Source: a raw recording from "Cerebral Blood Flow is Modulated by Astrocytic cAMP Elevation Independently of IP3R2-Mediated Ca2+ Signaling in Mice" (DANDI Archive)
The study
The authors ask whether raising cAMP in mouse cortical astrocytes changes vessel diameter, and whether this needs calcium release through IP3R2. bPAC, a bacterial enzyme that makes cAMP under blue light, is expressed in astrocytes by AAV.

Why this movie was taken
It is one of several recordings of bPAC and control mice given a 25 ms blue-light pulse; it was not chosen for what it shows. This is a bPAC mouse (male C57BL/6j, about 10 weeks, ketamine-xylazine), somatosensory cortex from above, one-photon macroscope. Left: albumin-mScarlet in plasma, so vessels are bright. Right: smoothed brightness change from the first 18 s, -5% (black) to +5% (white), mid-grey none. Bright lines along both walls mean widening, dark lines narrowing; one of each means movement. Slow, even brightening of all vessels can come from background bleaching. The clip runs 0-119.2 s, 150 frames 0.8 s apart, each averaging 4 raw frames, from part of a longer recording. The pulse is expected at about 19 s but was not stored in the file. Small sideways shifts and broad brightness changes were corrected. Scale not recorded; vessel types not labelled.

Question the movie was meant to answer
Do the surface vessels change in diameter or brightness after the expected light pulse, and if so where, when and in which direction?

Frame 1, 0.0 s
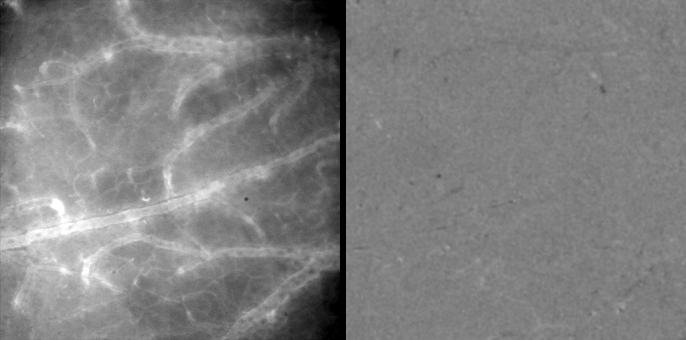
The cortical surface is being supplied and drained by a branching pial network, seen here because albumin-mScarlet fills the plasma. The long, straight, sharply bordered vessel crossing the field is probably an artery. The broader, mottled trunks that gather side branches are probably veins, though morphology alone does not settle this. Several branches end abruptly, probably where they dive into cortex, and a fine microvascular mesh lies between them.

Arterial diameter is normally set by smooth muscle tone, which responds to pressure, neurons, endothelium and astrocytes, whose endfeet wrap vessels inside the cortex and help form the glial layer beneath the pia. Veins have little contractile muscle and change calibre mostly passively. The bPAC astrocytes, themselves invisible here, should make cAMP when blue light arrives. The experiment asks whether that astrocytic signal alters vessel calibre; how it would reach the muscle, for instance through released vasoactive molecules or metabolites, is not shown by a plasma label.

The network is now near its baseline, about 19 s before the expected pulse. The change map is almost uniformly neutral, with only isolated flecks and faint short streaks along the straight vessel and a lower venous-looking trunk. Without matched lines on both walls, these probably reflect residual motion or passing blood cells rather than a change in tone.

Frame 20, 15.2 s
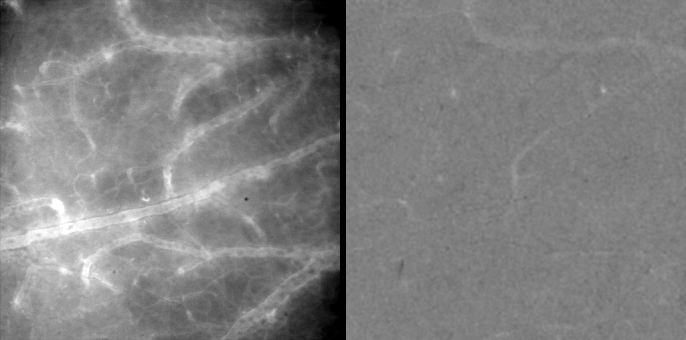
The smooth muscle of the straight vessel is probably already shifting its tone in this pre-pulse period, while the rest of the pial network rests. At 4.8 s the vessel is about 3% wider than its pre-pulse average, with faint bright lines along both walls; these are gone by 8 s, and by 10–14 s it is about 2% narrower, with weak dark streaks. Both walls move outward and inward by similar amounts and the vessel's centre barely shifts, so this is a calibre change rather than sideways movement. Spontaneous vasomotion fits, and would support calling this vessel an artery: in mouse cortex arterioles oscillate slowly while venules hardly change [PMC12096159]. Incompletely averaged cardiac or breathing pulsation remains possible.

By 15.2 s the upper trunk and the curved branch in mid-field, both venous-looking, are slightly brighter across the lumen, without distinct wall lines. This suggests a little more labelled plasma in the light path, perhaps from a shift in the plasma-to-red-cell ratio, rather than widening. Because all this precedes the expected pulse, it shows the background variation that any cAMP-driven response must exceed.

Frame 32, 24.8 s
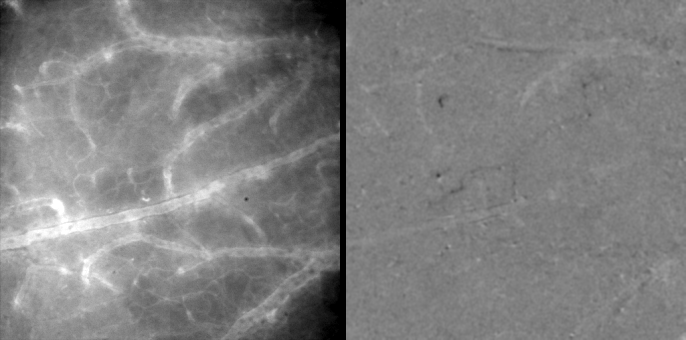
No coordinated calibre response is evident about 6 s after the expected pulse, and the sharpest change, in one small microvessel, began before it. The straight, probably arterial vessel goes from about 2% narrower at 18.4 s, with faint dark wall streaks, back to its average width at 20.0 s, with brief bright ones, and is about 1% narrower by 24.8 s. This lies within its pre-pulse range, so it is not evidence that astrocytic cAMP has relaxed its muscle.

A short microvessel in the tissue left of the upper trunk's side branch loses its plasma signal abruptly at 16.0–16.8 s and stays dark to 24.8 s. Red cells packing or stalling there would displace plasma; reduced filling is also possible. A capillary patch on the other side of that branch darkens briefly at 16.8 s and remains faintly dark. Fine vessels near the curved branch's lower end darken from 21.6 s. Such shifts therefore arise spontaneously.

The upper trunk develops parallel bright and dark bands from about 18 s, and its short side branch brightens across its lumen by 23.2 s. Venous tributaries often keep separate laminar streams after merging, so differing haematocrit could explain this; slight movement remains possible.

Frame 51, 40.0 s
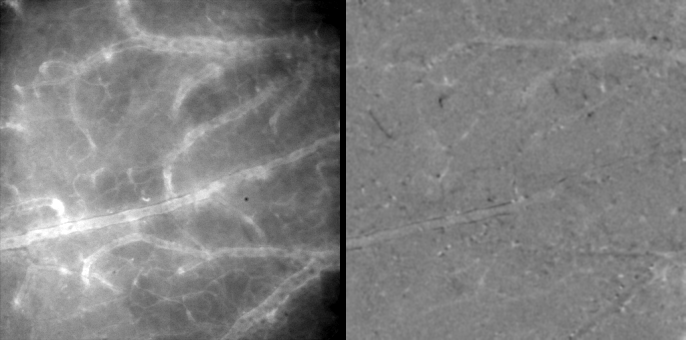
The straight, probably arterial vessel now narrows and recovers in slow cycles, probably through rhythmic smooth muscle tone, in the 20 s or so after the expected pulse. Paired dark lines appear along both walls at 27.2 s, and at 28.0 s the vessel is 5–6% narrower than its pre-pulse average; it is back at that average by 36.8 s and narrow again at 40.0 s. Both walls move inward equally, and distant stretches of the vessel change together. Neighbouring vessels do not sharpen or blur in step, so a focus change is unlikely even though the lumen brightens as the vessel narrows. The narrowing is deeper than the pre-pulse swings, but it recovers and recurs, so vasomotion fits better than one response to astrocytic cAMP; incompletely averaged pulsation remains an alternative.

The upper, venous-looking trunk becomes more evenly brighter across its lumen by 32.0 s and loses most of its banding, without matched wall lines. More plasma relative to red cells could explain this, though background bleaching may contribute. The dark fine vessels near the curved branch persist to 32.0 s and then fade, while a small lower branch brightens at 29.6 s and recovers by 40.0 s, so microvascular filling keeps shifting locally.

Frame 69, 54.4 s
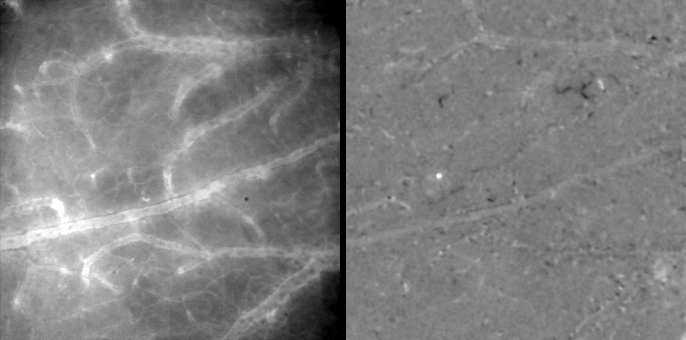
Individual microvessels change their contents sharply here, while the probable artery keeps cycling in calibre some 35 s after the expected pulse. A fine branching cluster beside the upper trunk's short side branch darkens faintly at 44.8 s, nearly recovers, then darkens strongly from about 51 s and is still dark at 54.4 s. Red cells packing or stalling in those capillaries would displace labelled plasma; reduced filling is also possible. In a long fine vessel below the trunk's tributary, short plasma-rich and plasma-poor stretches travel one way, so flow there can be followed; one bright stretch enters at about 42 s and has left by about 46 s.

A compact spot near a small mid-field branch appears faintly at 52.0 s and is intense by 54.4 s. Its surrounding halo is probably scattered or defocused light. A labelled aggregate or fluorescent cell lodging there is plausible; a small leak would be expected to spread.

The probable artery is about 5% narrower at 40.8 s, near its pre-pulse width at 44.8 s, about 5% narrower again at 51.2 s, and nearly recovered at 53.6 s. Both walls take part each time, which fits vasomotion rather than sustained narrowing.

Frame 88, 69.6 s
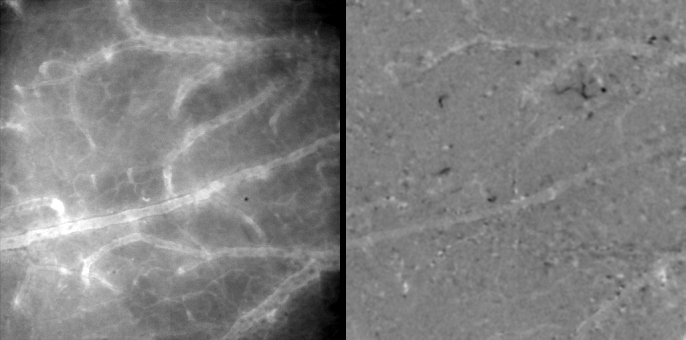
A fine vessel carries a slow stretch of plasma-rich blood away from the bright spot noted earlier, and red cells probably fill the short segment beside the spot as it ends. Brightening starts at the spot by 56.8 s, extends along the vessel by 62.4 s, then fades from the spot end first. The short segment beside the spot turns dark at 64.0 s and stays so. By 67.2 s the spot is gone and only a distal remnant is left. This order argues against a leak or a permanently lodged aggregate. The spot may be a vertical segment seen end-on, or a temporary plug that held back red cells but let plasma through.

The capillary cluster near the upper trunk's side branch stays dark throughout, consistent with a prolonged red-cell stall.

The probable artery narrows once more, to about 6% below its pre-pulse width at 57.6 s, and is back at that width by 62.4 s. Both walls move inward and the vessel's centre hardly shifts, so this is another cycle of tone rather than sideways movement. Several venous-looking branches brighten broadly without wall lines, so bleaching or more plasma is likelier than dilation.

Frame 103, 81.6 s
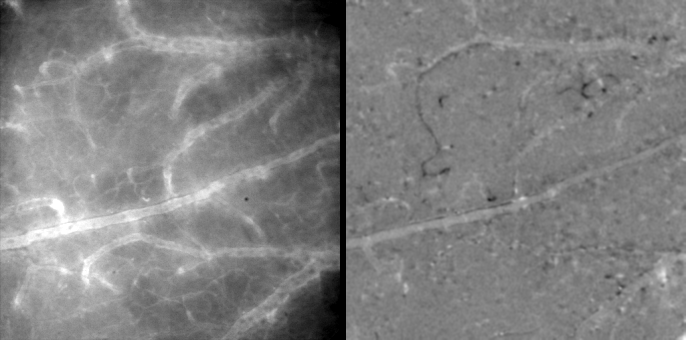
A long fine vessel fills with plasma-poor blood here, probably a column of red cells displacing albumin-mScarlet. It darkens faintly at 73.6 s from the hooked segment near the former spot up to the left limb of the upper trunk, and stays dark through 81.6 s. It shares only the neighbourhood of the former spot with the earlier plasma stretch and then takes a different arm, so the red cells need not be following that plasma. A dark line along the limb's near wall, leading toward the trunk, suggests that this vessel drains into a vein as a separate laminar stream, though movement could contribute.

The capillary cluster remains dark, but gains an arc from 75.2 s while its left arm weakens. Red cells are probably redistributing among its branches, so a wholly fixed stall is less likely.

The probable artery makes its largest swing so far: at 77.6 s it is about 3% wider than before the pulse, with clear bright lines along both walls, and by 81.6 s about 5% narrower, both walls having moved inward equally. A swing in both directions within 4 s fits vasomotion, or less probably pulsation, and not sustained cAMP-driven dilation.

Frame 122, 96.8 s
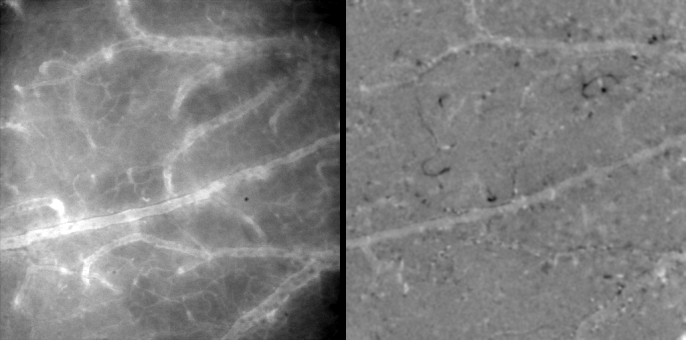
Red cells and plasma keep being redistributed among the capillaries, while the larger vessels show no lasting dilation nearly 80 s after the expected pulse. The long fine vessel draining toward the upper trunk's left limb stays plasma-poor at 84.0 s, partly recovers by 86.4–89.6 s, darkens again at 92.0–94.4 s, then fades along its upper stretch by 96.8 s while its hook remains dark. Intermittent trains of red cells, rather than one fixed column, fit this best.

In the dark capillary cluster, the left arm returns at 84.0 s and fades again by 96.8 s, but the core and arc persist. A lasting obstruction or slow, red-cell-packed flow at the core, with exchange in its side arms, is plausible.

The probable artery fluctuates less here, staying about 2–4% narrower than its pre-pulse average, while its lumen is brighter. Bleaching of the background or more plasma can explain the brightness; muscle relaxation would have widened the vessel. No lasting cAMP-driven calibre change is established, and these local capillary shifts cannot be tied to astrocytes.

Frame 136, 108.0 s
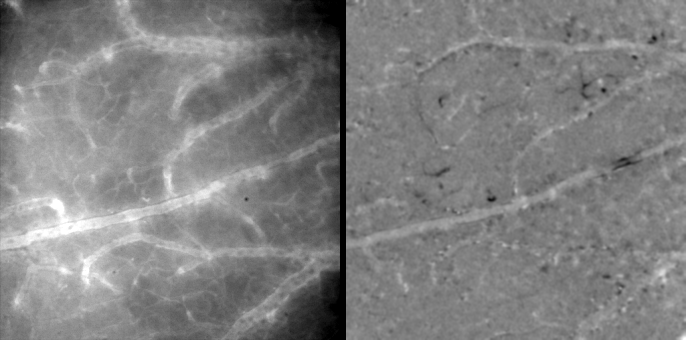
One short stretch of the probable artery, just beyond its mid-field bulge, now appears to constrict. A dark streak starts on one side at 100.8 s, streaks on both sides are present by 104.0 s, and they are strongest at 108.0 s, when the tightest part looks about a third narrower and its lumen has dimmed. The streaks lie where this stretch's walls showed fainter dark lines in earlier narrow phases, which favours wall narrowing by a small group of smooth muscle cells over a red-cell-rich stream. The rest of the artery swings from slightly wide at 100 s to nearly 6% narrow at 104.8 s and partly relaxes by 108.0 s, so the stretch joins the general narrowing and then fails to relax with it. It begins about 80 s after the expected pulse, too late and too local to assign to astrocytic cAMP.

The curved branch brightens progressively from 102.4 s in a narrow strip, without a clear matching line on its other wall, fitting a plasma-rich laminar stream or movement better than dilation.

The capillary cluster's core loses about half its darkness near 100 s and is dark again by about 104 s. Flow there probably resumes in part and then slows again, so its obstruction is not complete.

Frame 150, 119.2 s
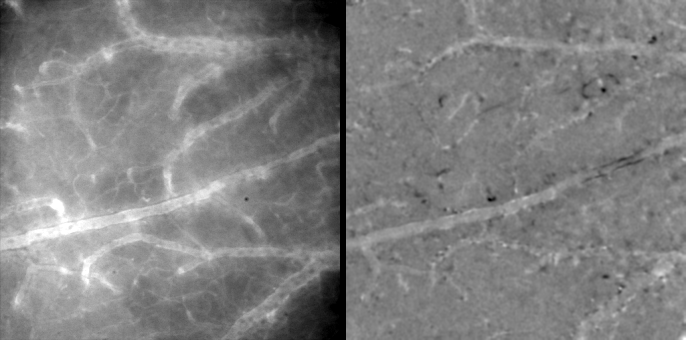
The short stretch of the probable artery beyond its mid-field bulge probably remains constricted to the end of the clip, and the affected length grows toward the bulge. The tightest part stays roughly 25–35% narrower in apparent width, and from 109.6 s its two dark streaks lengthen and mostly separate around a less-darkened lumen, favouring wall narrowing over a single red-cell-rich stream. By 112 s the neighbouring stretch at the bulge is about 10% narrower. The rest of the artery goes from about 5% narrow at 112.0 s to 2–3% wide at 115.2 s, with bright lines along its walls, while the short stretch stays tight. Local contraction has therefore separated from the vessel's shared rhythm, which probably explains why the pattern briefly shortens at 115.2 s.

The curved branch's bright strip breaks up by 109.6 s and only partly returns, so its progressive brightening was not a lasting dilation.

The long fine vessel's dark path largely clears by 119.2 s, but the short segment beside the former spot stays dark. The vessel that carried the plasma stretch now shows fixed bright and dark segments, so flow there has probably slowed or stopped. The capillary cluster's core is still dark.

About 100 s after the expected pulse, no sustained network-wide calibre response is evident; the late local narrowing cannot be tied to astrocytic cAMP without controls.

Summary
Pial vessels supply and drain the cortex. Arterial smooth muscle sets calibre, and bPAC astrocytes could influence it through cAMP, but the plasma label shows only the vessels. The straight vessel's calibre rises and falls irregularly at about 0.1 Hz throughout, both walls moving together in opposite directions, and fine side branches on its lower side brighten as it widens, so it is probably an artery showing vasomotion. Before the expected pulse it ranged from about 3% wide to 2% narrow; afterwards it narrowed to 5–6% below its pre-pulse average at 28, 41, 51, 58, 82, 105 and 112 s, recovering fully or partly between, and widened by up to 3% at 77.6 and 115.2 s. Its lumen and several venous-looking trunks slowly brightened, probably through background bleaching or more plasma. From 100.8 s, one short stretch narrowed by up to a third in apparent width and stayed narrow to 119.2 s.

Capillary contents changed more sharply. One microvessel went dark at 16 s, before the pulse, and stayed dark. A cluster darkened strongly from about 51 s, with a partial recovery near 100 s. A fine vessel carried plasma-rich blood at about 57–67 s, and a neighbouring path carried intermittently plasma-poor blood from 73.6 s, probably because red cells displaced plasma.

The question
The movie answers this partly. I see no prompt, sustained or network-wide dilation after the expected pulse: the artery is within its pre-pulse range at 20–25 s, and the later paired wall lines belong to repeated cycles. The artery averaged about 3% narrower at 25–60 s and 2% narrower afterwards. That is against dilation, but a few irregular cycles and an 18 s baseline could give such a difference by chance. The cycles are deeper after the pulse, yet they began before it. In three control recordings from the same set the larger vessels measured also brighten slowly, with average widths within about 1% of baseline, so the slow brightening is not specific to bPAC; a control artery also fluctuates, by about 1–2%. The one persistent candidate is the short stretch at 100.8–119.2 s, in the narrowing direction, about 80 s late. Changes in penetrating arterioles cannot be excluded. With the pulse time unstored and different mice as controls, this recording cannot establish or rule out an astrocytic cAMP effect.

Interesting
First, the artery's slow rhythm is shared along its length but not with the veins, whose signal tends to dim weakly when it widens. Vasomotion is likely (moderate to high confidence); heartbeat or breathing sampled too slowly could mimic it. Faster imaging with an ECG would decide, and repeated pulses would show whether light changes its depth.

Second, the late narrowing occupies only one stretch and persists while the rest of the artery widens at 115.2 s. Contraction of a few smooth muscle cells is plausible (moderate confidence). Higher-resolution diameter imaging with labelled smooth muscle and its calcium would test it.

Third, the capillary cluster stays mostly dark for over a minute, and another microvessel from 16 s to the end. In two-photon work on mouse cortex most capillary stalls lasted under 8 s [PMC10495839], so these would be long ones; slow red-cell-packed flow or reduced filling could look the same. The fine vessel's plasma stretch, starting at a transient bright spot, could reflect a temporary plug that passed plasma but not red cells (low confidence). Two-photon line scans with labelled red cells and leukocytes would distinguish these, and sham-light controls would test any link to the pulse.

